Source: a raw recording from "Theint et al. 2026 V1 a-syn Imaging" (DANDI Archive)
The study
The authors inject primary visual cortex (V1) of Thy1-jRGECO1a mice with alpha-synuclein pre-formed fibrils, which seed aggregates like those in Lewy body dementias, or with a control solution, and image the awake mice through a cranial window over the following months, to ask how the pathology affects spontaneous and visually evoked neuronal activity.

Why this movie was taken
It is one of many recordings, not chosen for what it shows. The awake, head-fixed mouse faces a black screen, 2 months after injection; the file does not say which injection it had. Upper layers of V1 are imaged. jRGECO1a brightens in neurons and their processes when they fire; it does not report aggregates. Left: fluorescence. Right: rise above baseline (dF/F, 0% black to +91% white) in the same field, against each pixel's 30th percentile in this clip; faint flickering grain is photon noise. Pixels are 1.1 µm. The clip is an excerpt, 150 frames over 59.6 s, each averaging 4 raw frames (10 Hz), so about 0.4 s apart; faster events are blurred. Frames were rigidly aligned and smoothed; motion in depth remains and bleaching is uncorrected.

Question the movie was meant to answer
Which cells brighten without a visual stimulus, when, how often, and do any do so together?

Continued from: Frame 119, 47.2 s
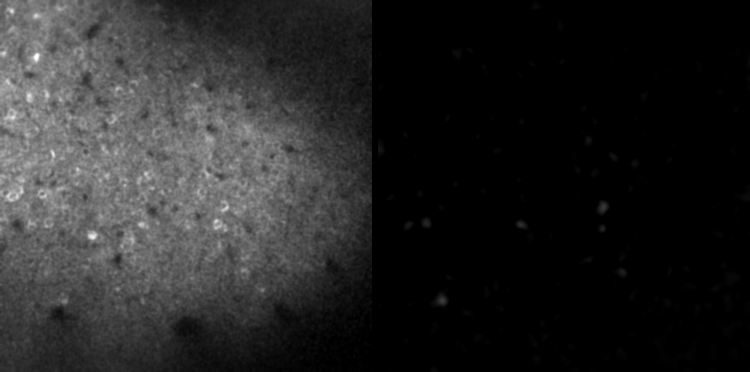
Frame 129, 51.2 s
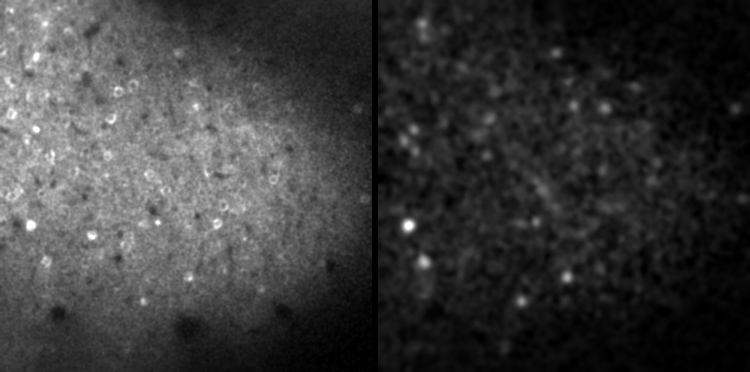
The network makes a weak recovery, falls back to near silence by 50.0 s, then climbs into broad co-activity from 50.8 s. An edge neuron is briefly active at 47.6 s. At 49.2 s several scattered neurons brighten; the strongest is up for that frame only, and another at the edge is strong only at 49.6 s. Both gain their outlines as they rise, which brief firing or a small local shift could produce. One neuron visible at both 48.4 and 49.2 s strengthens between them, a firmer sign of spiking. At 50.0 and 50.4 s the neuropil is about 9–11% below its median.

Neuropil jumps at 50.8 s and is about 8% above its median by 51.2 s, when about eight somata stand out from their surroundings. The edge neuron builds from about half of full scale at 50.8 s to the top at 51.2 s, so a real burst is likely.

A faint streak appears at 51.2 s, differing in place and orientation from the one at 30.8 s, and is a poor guide to repeated displacement. Unlike at 30.8 s, the tissue texture is not measurably changed, so this wave probably reflects shared input. Running or arousal could supply it, but behaviour is not shown.

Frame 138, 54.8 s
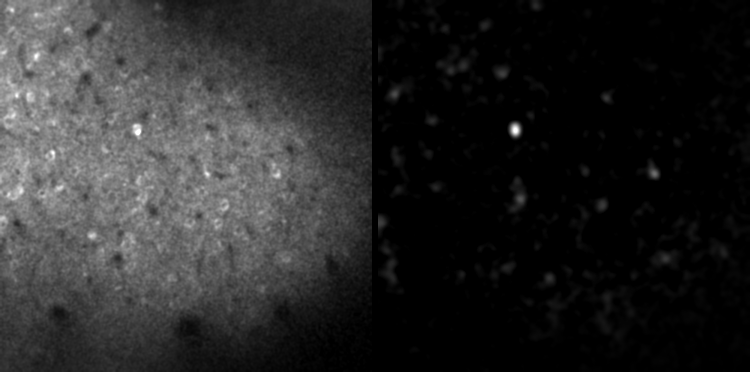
The network's broad activity narrows to one dominant neuron, which then stops as another takes over. A mid-field neuron, inconspicuous at 51.2 s, reaches the top of the dF/F scale at 51.6 s and stays there to 53.6 s while surrounding cells come and go. With a sensor that clears in well under a second, two seconds at maximum needs repeated spiking. It is falling by 54.0 s and about half of full scale at 54.4 s, as expected once firing stops.

Neuropil peaks at 51.6–52.0 s, about 11% above its median. At 52.0 s the tissue texture changes across the whole field, more than at any earlier time, and it has still not returned by 54.8 s. The brain has therefore probably settled at a different depth. The dominant neuron rose before this change, which supports real firing. A close neighbour bright at 52.8 s but gone by 53.2 s, a thin process visible at 52.0–52.8 s, and the joint fade of two edge neurons after 52.4 s are less certain.

By 54.0 s a different neuron is near maximum and remains so at 54.8 s, when neuropil has dropped to below its usual level, so its firing probably continues or has only just ended.

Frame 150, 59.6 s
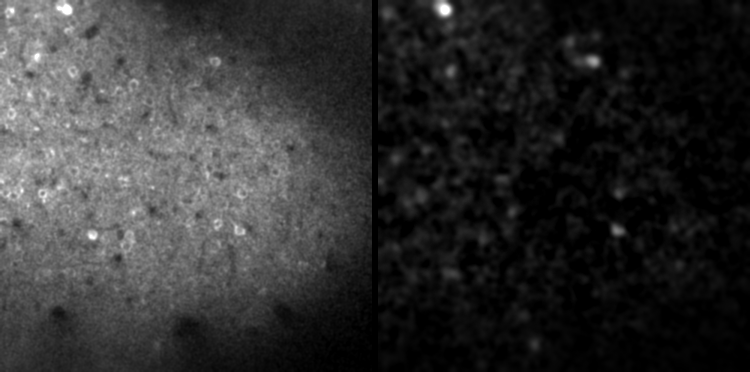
The network hands activity between single neurons, passes through a low that rivals the one at 20.4 s, then starts to recover as the clip ends. The neuron dominant at 54.8 s is clearly weaker by 55.6 s and nearly gone by 56.4 s, so its firing had probably ended and calcium was being cleared. Another, visible at 54.8 and 56.4 s, is strong only at 55.6 s, as a brief burst would be. At 57.2–57.6 s the neuropil lies about 14% below its median everywhere. Resting somata keep most of their excess brightness, so this is probably a lull in dendritic and axonal activity rather than a dip in intensity.

One neuron then brightens at 58.0 and 58.4 s and is weak by 58.8 s with its ring still in focus, another credible burst. A field-edge neuron climbs from 58.0 s to near the top of the scale at 59.6 s, probably as repeated spikes add calcium. A neuron near the dark tissue also strengthens between 58.8 and 59.6 s. Neuropil returns to about its usual level. The tissue has stayed in the altered position reached at 52.0 s, so comparison with earlier baselines is less secure. Across the clip, waves gather more somata than independent timing would, yet individual bursts remain the best-resolved events.

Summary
Firing lets calcium into upper-layer V1 neurons, and jRGECO1a brightens, then fades as calcium is cleared. Without a visual stimulus, small, changing subsets of neurons fired against a neuropil signal that repeatedly rose and fell. The network began mostly quiet, built overlapping activity at 4.4–5.2 s, and had further waves around 9.2, 17.2, 30.4–32.4, 40.8–41.2 and 50.8–52.0 s. Between them neuropil fell 8–14% below its median, including at 12.0, 15.6, 20.4, 33.6, 36.8, 42.4, 50.4 and 57.2 s, deepest at 20.4 and 57.2 s. Individual cells kept their own schedules: one mid-field neuron peaked at 40.4–40.8 s and was falling by 41.2 s, while an edge neuron continued to 41.6 s; another stayed at maximum from 51.6 to 53.6 s. The clip ended in a weak recovery led by a few strong cells. Recurrent circuits, thalamic input and arousal could supply the shared drive, but none was measured. The tissue shifted at some waves, notably 5.2, 30.8 and 52.0 s, the last lasting to the end. The lows show no such shift before 52.0 s; resting somata dimmed little while the neuropil around them lost about 10%, so those lows are probably real lulls in dendritic and axonal activity.

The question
The movie answers partly. Of about 155 soma-sized spots that brightened at some time, 126 rose at least 25% above their surroundings: 48 once, 16 twice and 62 three times or more in the minute. About two thirds of these events lasted one 0.4 s frame and nearly nine in ten lasted 0.8 s or less; some counts will include cells passing through focus. A typical frame had three active, and the lows mostly none. The firmest events stay in focus: one of a touching pair (30.8–32.8 s), single cells at 24.0 and 38.4 s, and the mid-field neuron at 39.6–41.2 s. Cells do rise together more than independent timing predicts: up to 19 at 5.2 s, against about 12 at most in time-shuffled data, and the excess remains when frames with tissue shifts are left out. This is loose co-activity within waves, not one synchronous discharge, because onsets and endings are staggered. Any effect of alpha-synuclein cannot be judged.

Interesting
1. Neighbours can brighten in the same episode but peak or stop separately (12.4–13.6, 46.0–46.4 s). Yet once neuropil is subtracted, pairs 25–50 µm apart are barely more correlated than pairs 200–400 µm apart, and both values are near zero. The shared component is therefore mostly field-wide. In other V1 recordings neuropil fluctuations are likewise coherent over at least 200 µm while cell pairs are weakly correlated (PMC5519560). Confidence is moderate; faster recordings would show whether order within a wave repeats.

2. Some waves coincide with a change in the tissue itself (5.2, 30.8 and above all 52.0 s) and others do not (17.2, 41.2, 43.2, 51.2 s). Two neurons beside the dark tissue appear together at 13.6 and 30.8 s, when texture changed. Running may displace the tissue and change firing, but in darkness only 28% of V1 excitatory neurons responded to running, against 47% during gratings (PMC5030095). Recording pupil, running and a calcium-independent fluorophore would separate movement, state and blood volume.

3. One soma is bright in raw fluorescence throughout, yet usually near its own baseline even when a touching neighbour fires. jRGECO1a can accumulate in lysosomes as bright, unresponsive puncta (PMC4846379), which is one explanation; high resting calcium, abundant sensor or poor health are others. Confidence is low. Lifetime imaging, plus histology for lysosomes and phosphorylated alpha-synuclein, could distinguish these.

